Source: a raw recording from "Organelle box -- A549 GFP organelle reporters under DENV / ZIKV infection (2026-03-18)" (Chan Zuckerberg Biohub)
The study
Live A549 human lung adenocarcinoma cells, each well carrying one GFP-tagged organelle marker, were imaged in 3D every 6 h on a spinning-disk confocal: two uninfected wells, one with Dengue virus and one with Zika virus. The collection allows organelles and cell shape to be compared between conditions.

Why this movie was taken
It is one field of uninfected control well B6; the RAB11A set has 18 uninfected, 9 Dengue and 9 Zika fields. It was not chosen for any event. Left: GFP-tagged RAB11A, a marker for recycling endosomes, as the archive's maximum projection, which may not span the whole cell depth; reduced in size, gamma 0.7, fixed contrast, brightest parts may saturate. Right: label-free phase reconstructed from brightfield, one plane. Scale 0.353 µm per pixel. Only 4 frames, at 0, 6, 12 and 18 h after the first; filming began a few hours after virus was added to the infected wells. Cells can move, divide or detach unseen between frames. Bleaching, drift and focus are uncorrected. Fields of one well may overlap and are not independent replicates.

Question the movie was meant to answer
Without virus, how do the RAB11A signal, cell shape and cell coverage compare across 18 h, as a baseline for infected wells?

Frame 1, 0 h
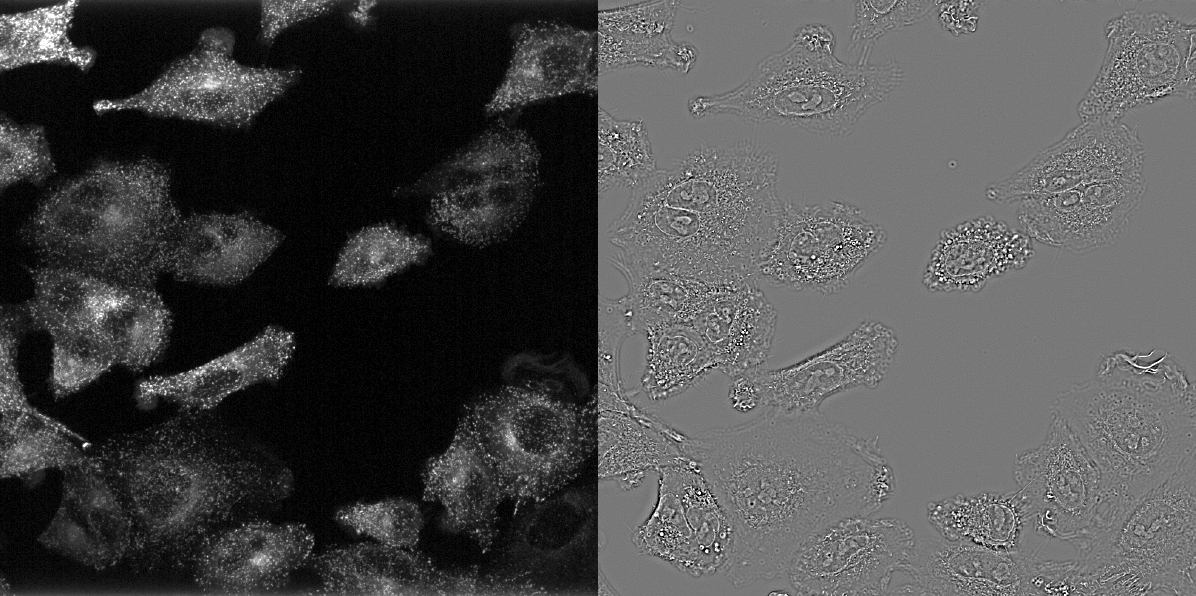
These A549 cells are a lung adenocarcinoma line with alveolar type II-like features, and they continually internalise surface membrane and return much of it. RAB11A is a small GTPase that helps run the slower return route. In other cells, its GTP-bound form sits on recycling endosomes and recruits FIP adaptors and motors, which carry cargo such as transferrin receptor and integrins from a hub near the centrosome to the surface. Dengue and Zika enter by endocytosis and remodel ER membranes, so infected wells may show altered endosome distribution or cell shape. This uninfected field shows what 18 h of culture does by itself.

The cells are attached and mostly well spread, below confluence, with clusters beside open substrate. RAB11A marks many small puncta throughout the cytoplasm, and several cells add a denser patch beside the nucleus, consistent with a pericentrosomal recycling hub. Nuclei are largely spared. The weaker haze between puncta could be cytosolic RAB11A or unresolved vesicles. One elongated cell gathers puncta at the tip of a thin process, probably a retracting tail, though a single frame cannot give direction. Signal differs between neighbours, probably through expression level and cell thickness. Phase shows nucleoli and abundant granules, densest in the compact cells.

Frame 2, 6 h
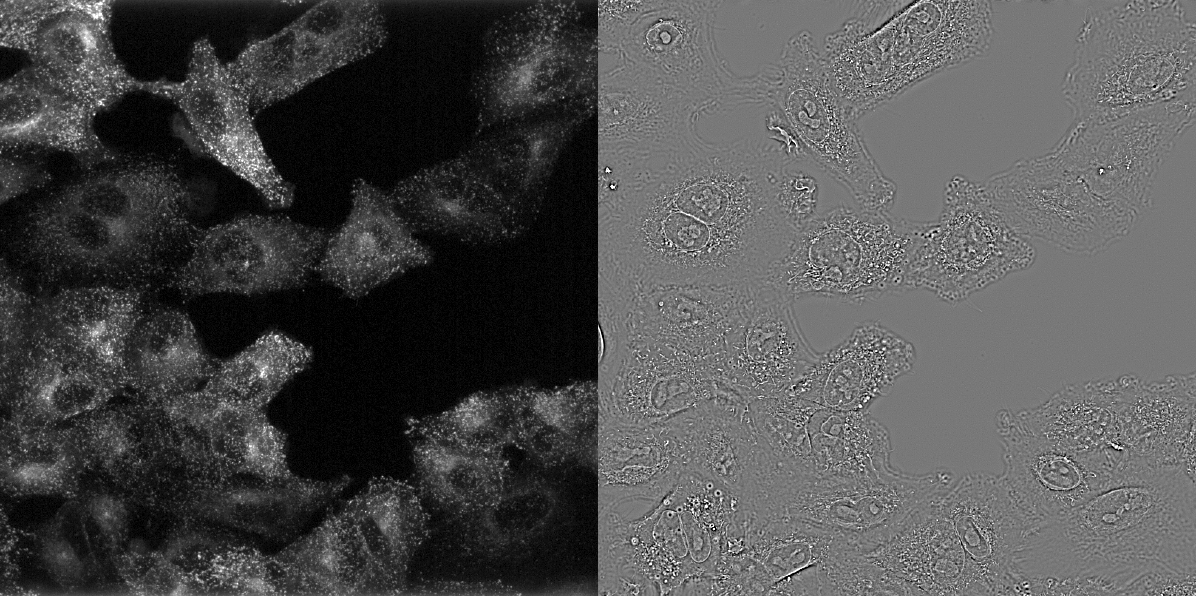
The cells are spreading and joining into a more continuous sheet, so this uninfected population covers about 75% of the field in phase, up from about 57%. Coverage grows in both halves and most in the upper half, where cells now bridge what was open substrate. The compact, granular cell in the middle has flattened into a polygon, its footprint larger by more than half, and now touches neighbours on both sides, probably through actin-driven protrusion and new adhesions. Countable nuclei rise only from about 27 to 31, so spreading probably leads here, with migration, entry from outside and unseen divisions adding to it; no cell is caught in obvious mitosis.

RAB11A keeps its scattered puncta and juxtanuclear patches, so the recycling layout survives this reshaping. The large cell beside the central gap stays put, its two nuclei sharing one RAB11A patch, which suggests one binucleate cell. Its signal falls by over a third while the mean over covered area falls by about a tenth, so thinning is likelier than bleaching alone, though focus could contribute. Puncta also occupy a narrow strand linking two upper cells. The elongated cell there cannot be matched securely to the tailed one at 0 h, so the retraction guess stays untested.

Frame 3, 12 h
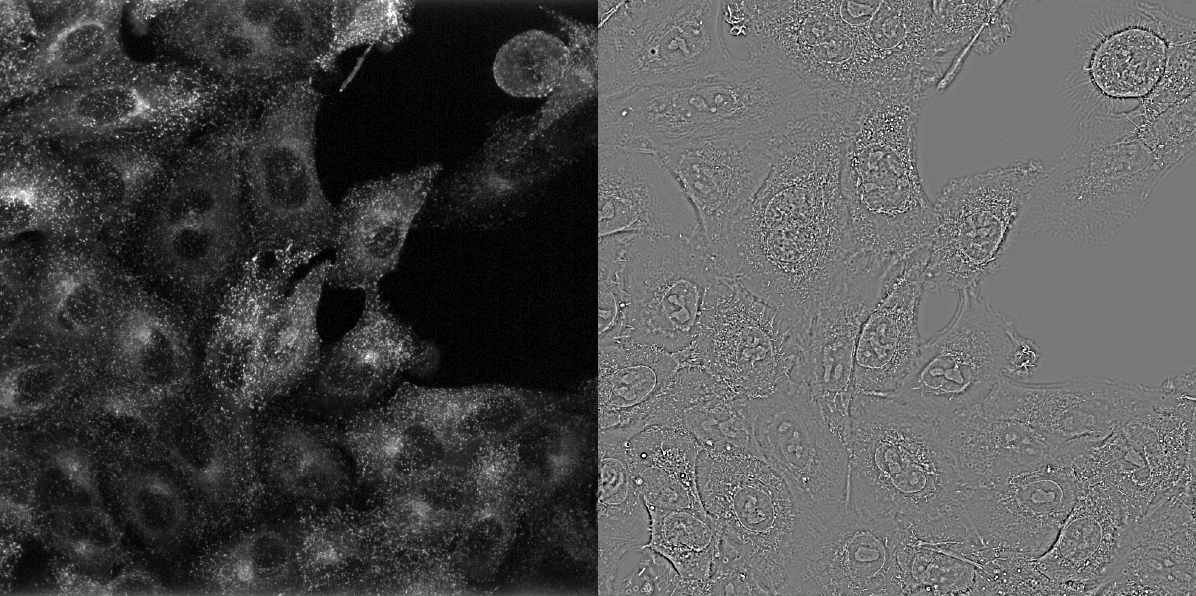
The uninfected cells keep closing the sheet: they now cover about 86% of the field, including most of the central and lower gap, leaving bare substrate mainly toward the upper right and right. Countable nuclei reach about 37, so cell number is rising too. Many cells have moved or changed shape too much to match across 6 h, so spreading, migration and unseen divisions cannot be separated. Smooth concave free edges suggest actomyosin tension between adhesions.

One cell at the upper margin, about 25 µm across, has rounded up inside a halo of fine radial fibres, probably retraction fibres left as it withdrew. RAB11A is strongest at its rim and no juxtanuclear hub stands out; in place of a smooth nuclear void there is an irregular, elongated dim zone about 13 by 6 µm, which chromosomes excluding endosomes would produce. Mitosis is therefore the likeliest reading, since cells dismantle adhesions and leave such fibres at mitotic entry (PMC9106588), but without a DNA label a detaching cell is not excluded.

RAB11A otherwise keeps its scattered puncta and juxtanuclear hubs. Puncta also dot the ragged edge of a bright central cell, and near-continuous signal fills a thin straight process above, both probably retracting margins. A cell with two nuclear voids flanking one RAB11A patch may be the earlier binucleate cell, displaced by roughly 35 µm.

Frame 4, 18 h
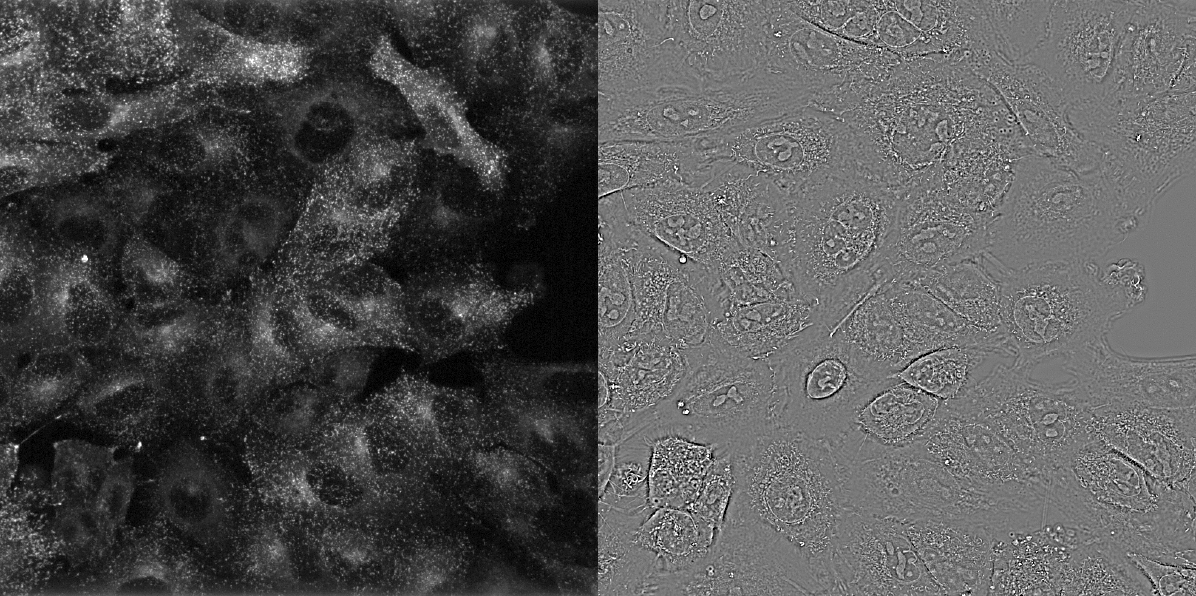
The uninfected cells have nearly completed the sheet, now about 97% of the field: flattened cells with thin lamellae occupy most of the former upper-right gap, leaving obvious bare substrate mainly at the right margin. Countable nuclei rise from about 37 to 49, faster than the covered area, so more cells, by division or entry from outside, explain this closure better than further spreading; cells moving into the gap distributed them. RAB11A is very weak in some thin lamellae, so the marker alone would slightly underestimate coverage. The rounded cell is gone, and two flat, dim cells lie side by side near its position, each with a RAB11A hub. That fits completed mitosis, but migration into the space after detachment is not excluded.

RAB11A puncta and juxtanuclear hubs persist in most of the crowded cells, so closure did not generally disperse or collapse the recycling compartment. A two-nucleus cell with RAB11A between its nuclei lies near the centre, perhaps the one seen earlier. A bright, elongated cell lies among dim, spread neighbours, again pointing to differences in expression or thickness. At lower left, a compact, granular group has sharp phase borders, short radial fibres and a small gap beside it, suggesting local contraction; its RAB11A is hazier, without the distinct hubs seen there at 12 h. Growing cell number and spreading changed coverage and shape without virus, so infected wells need comparison at matched time and density.

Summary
A549 cells hold their shape and territory through adhesion and actin, while recycling endosomes return internalised membrane and cargo to the surface; in other cells RAB11A helps form and tether the recycling vesicles that carry transferrin receptor (PMC4571095). At 0 h, attached cells formed clusters beside open substrate, with scattered RAB11A puncta and, in several cells, a juxtanuclear patch. By 6 h they had spread and joined in both halves of the field, most in the upper half, and a compact granular cell had flattened. By 12 h most of the central and lower gap was occupied, and one rounded cell, probably in mitosis, carried fibres consistent with retraction fibres. By 18 h the sheet was nearly continuous, with obvious bare substrate mainly at the right margin. Countable nuclei rose from about 27 to 31, 37 and 49, so spreading probably led at first but cannot explain closure: covered area per nucleus ended close to where it began. Division, entry from outside, or both must have contributed. A549 cells elsewhere divide about every 21 h (PMC4964947), which would give nearly this increase by itself. The recycling layout persisted in most cells, although these images show endosome position, not transport.

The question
Partly answered. Phase coverage rises from about 57% to 75%, 86% and 97% of the field, and RAB11A coverage from about 51% to 95%; phase gives the safer estimate because thin lamellae and some cells carry little RAB11A signal. Cells changed from separate or clustered shapes at 0 h to mostly contiguous, flattened ones at 18 h, although elongated and compact cells remain. RAB11A stays punctate with juxtanuclear patches in every frame. Its mean over covered area falls only by about a tenth, but brightness varies strongly between cells, and thickness, expression, bleaching and focus prevent a firm reading of that trend. Nuclei were counted by eye and some are hidden, so the counts are approximate. One field with 6 h gaps cannot establish division rates or well-to-well variation. Infected wells should be matched for time and density.

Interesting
1. At 0 and 6 h, a large cell has two adjacent nuclei beside one RAB11A patch, and a similar cell, probably the same one displaced, is present at 12 and 18 h. It may be binucleate, with one shared recycling centre, after failed cytokinesis or fusion. Confidence is moderate for two nuclei in one cell, low for the cause and for the later match. Membrane and centrosome labels, with imaging every few minutes, would test this.

2. RAB11A signal is concentrated at the tip of a thin tail at 0 h and in a straight process at 12 h, and puncta dot a ragged edge. Recycling endosomes might supply or recover membrane and integrins at retracting margins, or the signal might simply be trapped in narrow cytoplasm or plasma membrane. Confidence is moderate for accumulation in the tip, low for function. Fast imaging with a volume marker, integrin labelling and RAB11A depletion would separate these.

3. At 18 h, a compact, granular group at lower left has sharp phase borders and radial fibres, and its RAB11A is hazy where cells in that place had distinct hubs through 12 h. Contraction and thickening could blur the hubs, stress could disperse them, or different cells could have moved in. Confidence is moderate for the weaker hubs, low for the cause. Full-depth imaging every few minutes with membrane, centrosome and caspase reporters would distinguish these.

